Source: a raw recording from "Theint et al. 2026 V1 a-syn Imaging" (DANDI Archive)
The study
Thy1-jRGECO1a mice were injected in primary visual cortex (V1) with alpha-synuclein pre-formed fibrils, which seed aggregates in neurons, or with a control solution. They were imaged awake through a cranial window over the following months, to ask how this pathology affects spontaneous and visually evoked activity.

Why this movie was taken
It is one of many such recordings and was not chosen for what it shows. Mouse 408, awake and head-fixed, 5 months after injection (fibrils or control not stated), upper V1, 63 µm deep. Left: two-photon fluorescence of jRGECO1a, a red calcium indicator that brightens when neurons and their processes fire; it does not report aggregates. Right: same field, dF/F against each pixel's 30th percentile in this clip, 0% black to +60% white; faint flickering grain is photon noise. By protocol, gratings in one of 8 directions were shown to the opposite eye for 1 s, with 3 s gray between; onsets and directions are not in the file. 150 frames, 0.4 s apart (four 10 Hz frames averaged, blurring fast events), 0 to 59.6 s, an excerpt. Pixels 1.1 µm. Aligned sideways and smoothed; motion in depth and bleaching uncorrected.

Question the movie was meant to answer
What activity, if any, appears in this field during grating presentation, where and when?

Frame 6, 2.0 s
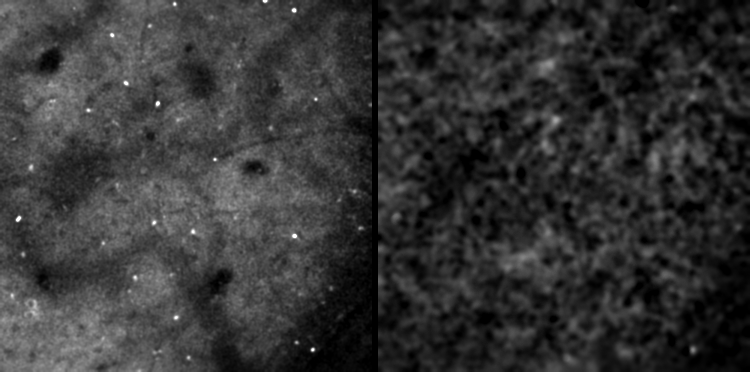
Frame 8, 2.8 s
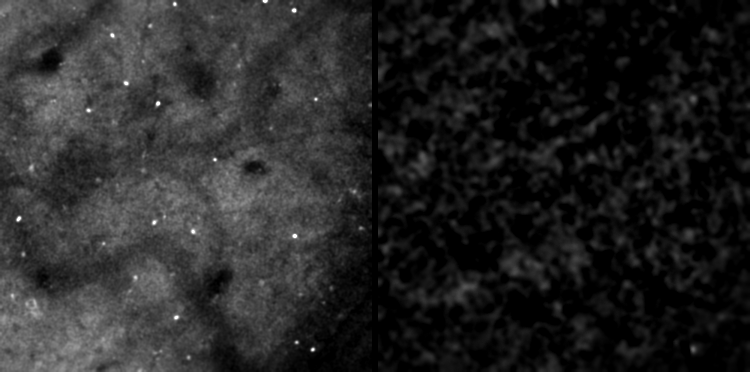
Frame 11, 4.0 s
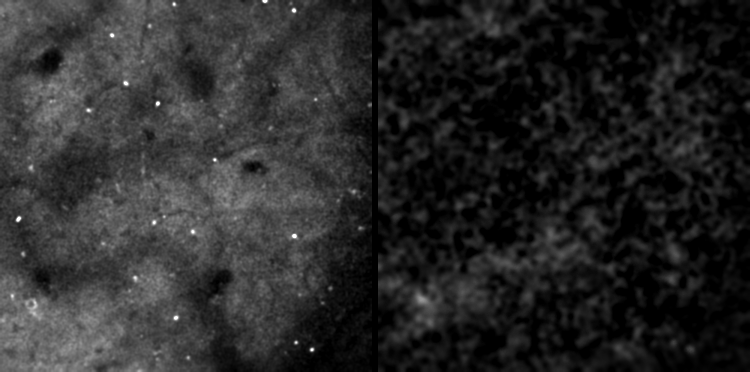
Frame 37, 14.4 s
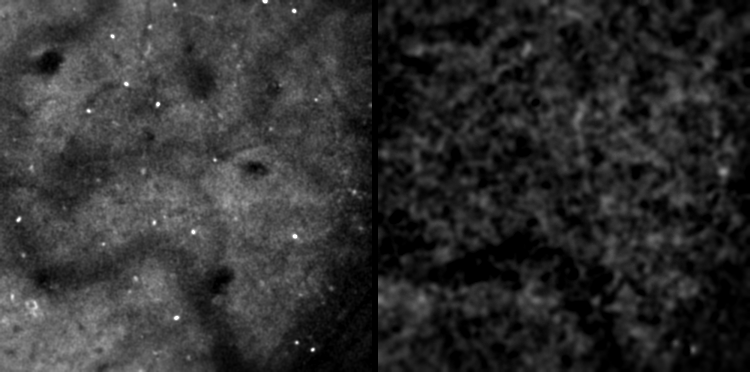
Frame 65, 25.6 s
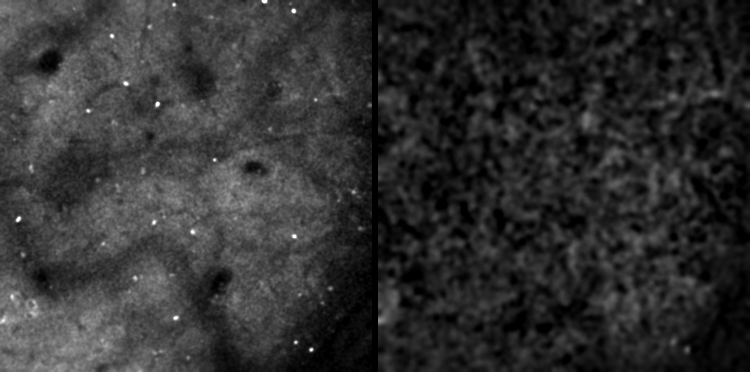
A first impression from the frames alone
Layer 1 neuropil pulses at the grating period. The frames show shared dF/F rises of roughly 5-13% near 1.6, 5.6, 9.6, 13.6, 17.6, 21.6, 25.6, 29.6, 37.6, 41.6, 45.6, 49.6, 53.6 and 57.6 s, with the field nearly silent between many of them. Keeping one phase over so many 4 s periods is hard to explain by spontaneous activity. It fits visual drive to many fine dendrites and axons (inference). Onsets are not in the file, so arousal or movement locked to the stimulus remains possible.

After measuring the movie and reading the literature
Whole field brightens every four seconds during gratings
While a mouse was shown a moving pattern about every four seconds, the fine nerve fibres near the surface of its visual cortex brightened together by a few per cent on nearly every cycle, most likely an ordinary response to the pattern.

Cause could not be tested: the file has no stimulus onsets, running or pupil trace, and there is no gray-screen clip of this mouse. What can be tested is whether the beat is real and whether it is calcium.

It is real. The superficial neuropil brightens with a fitted period of 3.990 s, against a 4 s grating cycle. In 15 of 15 cycles it is higher at the peak than at the trough when both are chosen from the other cycles, by 6.6% on average; the same test gives 1 of 15 in the spontaneous clip. Phase and amplitude agree in both halves of the clip. The first reader's list is tidier than the data: 41.6 s lies on the fall of a larger event, several cycles rise by 1-2% only, and unlocked rises of 5-12% occur between beats.

Processing is unlikely to have made it. Averaging four frames has no 4 s component; a breathing rhythm near 2.25 or 2.75 Hz could alias to 4 s, but it would be strongly attenuated and would need to hold its rate for a minute (inference). The excerpt is 60 of 150 s, so persistence beyond it is unknown. The 30th-percentile dF/F panel was not used for the counts.

Is it calcium? Bright constant puncta do not follow it, whereas an injected gain change of the same size shows up fully. Added light would be uniform, but the change grows with brightness. Depth motion is constrained less: the punctum test would have caught changes of about 10%, not 2-5%.

Vision or arousal? The map of the locked pulse repeats, and differs from the map of the ongoing unlocked fluctuations (0.28 after correction). That favours a distinct drive over entrained global fluctuation, without excluding grating-triggered arousal. Mouse 932 counts against it, with similar maps (0.74).

Repetition is limited. The same mouse at 76 um shows the pulse in 15 of 15 cycles. Mouse 932 is locked but with a different waveform, and its puncta and dark regions also change, so artefact is not excluded there. The 15 um movie is marginal and mouse 329 is negative. The clean claim therefore covers one mouse and two movies.

The likeliest reading is ordinary: reliable, broad neuropil responses to gratings in mouse V1 are published (PMC5519560). Locomotion also drives superficial tufts (PMC6974354), and movement can pass for a sensory response (PMC9905016). The source paper could not be opened. With treatment unstated, this says nothing about alpha-synuclein.

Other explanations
Probabilities are exclusive and sum to 100% with the 65% above.
1. Arousal or small movement triggered by each grating (22%). For: broad, variable, and a published precedent for sounds in V1 (PMC9905016). Against: only the distinct spatial map, which is indirect. No behaviour recorded.
2. Depth motion locked to the stimulus (6%). Against: puncta changes net of ring do not repeat between halves of the cycles (r 0.08-0.09), lateral shifts fold to 0.08 px or less, image correlation is flat, and 77% of the 0.25 Hz amplitude survives removal of five puncta components. Limit found by injection: random per-punctum changes of 10% would give r 0.52, but 5% only 0.23 and 2% 0.13, so small depth motion is not excluded. Peak-minus-trough puncta mean is 1.2%, sem 0.7. In the 76 um and 932 movies the puncta changes do repeat (r 0.49, 0.57), and net puncta means are non-zero at 15 um (4.2%, sem 1.6) and in 932 (4.1%, sem 0.7), which counts against using those movies as clean replicates.
3. Monitor light in the red channel (3%). Against: change scales with brightness, but a uniform part of 1.6-4.1 of about 15 units is allowed. In 932 the intercept is 6.3, so light or depth background is not excluded there.
4. Chance or a spontaneous rhythm near 4 s (2%). The spontaneous clip has a 4.6 s line, so period alone is weak evidence.
5. Gain, laser power or aliasing (2%). An injected 6.6% gain moves puncta by 6.6% (1.2 to 7.8%); not seen.

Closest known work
Nearest: PMC5519560 (opened): neuropil in mouse V1 layer 2/3 responds to gratings more reliably than somata, coherent to at least 200 um. Same: bulk neuropil response to gratings, including awake mice. Differs: OGB/GCaMP6s, 150-250 um deep, known onsets. What is left as new is only depth (63 um), indicator and disease setting, none of which changes the biology shown.
PMC6974354 (opened): gratings and locomotion both raise calcium in V1 layer 5 apical tufts; supports both leading readings. Differs: single labelled neurons.
PMC6181368 (opened): Thy1-jRGECO1a V1 cells respond to gratings, half-decay 110-180 ms, compatible with a pulse of one or two 0.4 s frames. Differs: somata at 100-250 um.
PMC6971207 (opened): layer 4 neuropil responses to phase-reversing gratings. Differs: endoscope, layer 4.
PMC9905016 (opened): small body movements predict sound-evoked V1 activity; precedent for the arousal rival. Differs: sounds, Neuropixels.
PMC8643497, PMC11733020 (not opened; search results only): cortical alpha-synuclein and circuit dysfunction; the openings shown do not mention superficial neuropil pulses.

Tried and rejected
Common stimulus phase from raw frame numbers: peak phases differ between movies (0.97, 3.40, 0.21, 0.09 s), so onsets cannot be recovered. Repeat of an 8-direction order (32 s): residual spatial similarity at lag 8 is -0.13, like other lags. The earlier in-sample count (15/15) is replaced by the leave-one-out count. A one-frame field dip in mouse 932 (-6.1% in folded bin 8) scales with brightness and remains unexplained. One script crashed on formatting and was rerun. The reliability-corrected map value for the spontaneous clip is meaningless because its locked map does not repeat (-0.14).

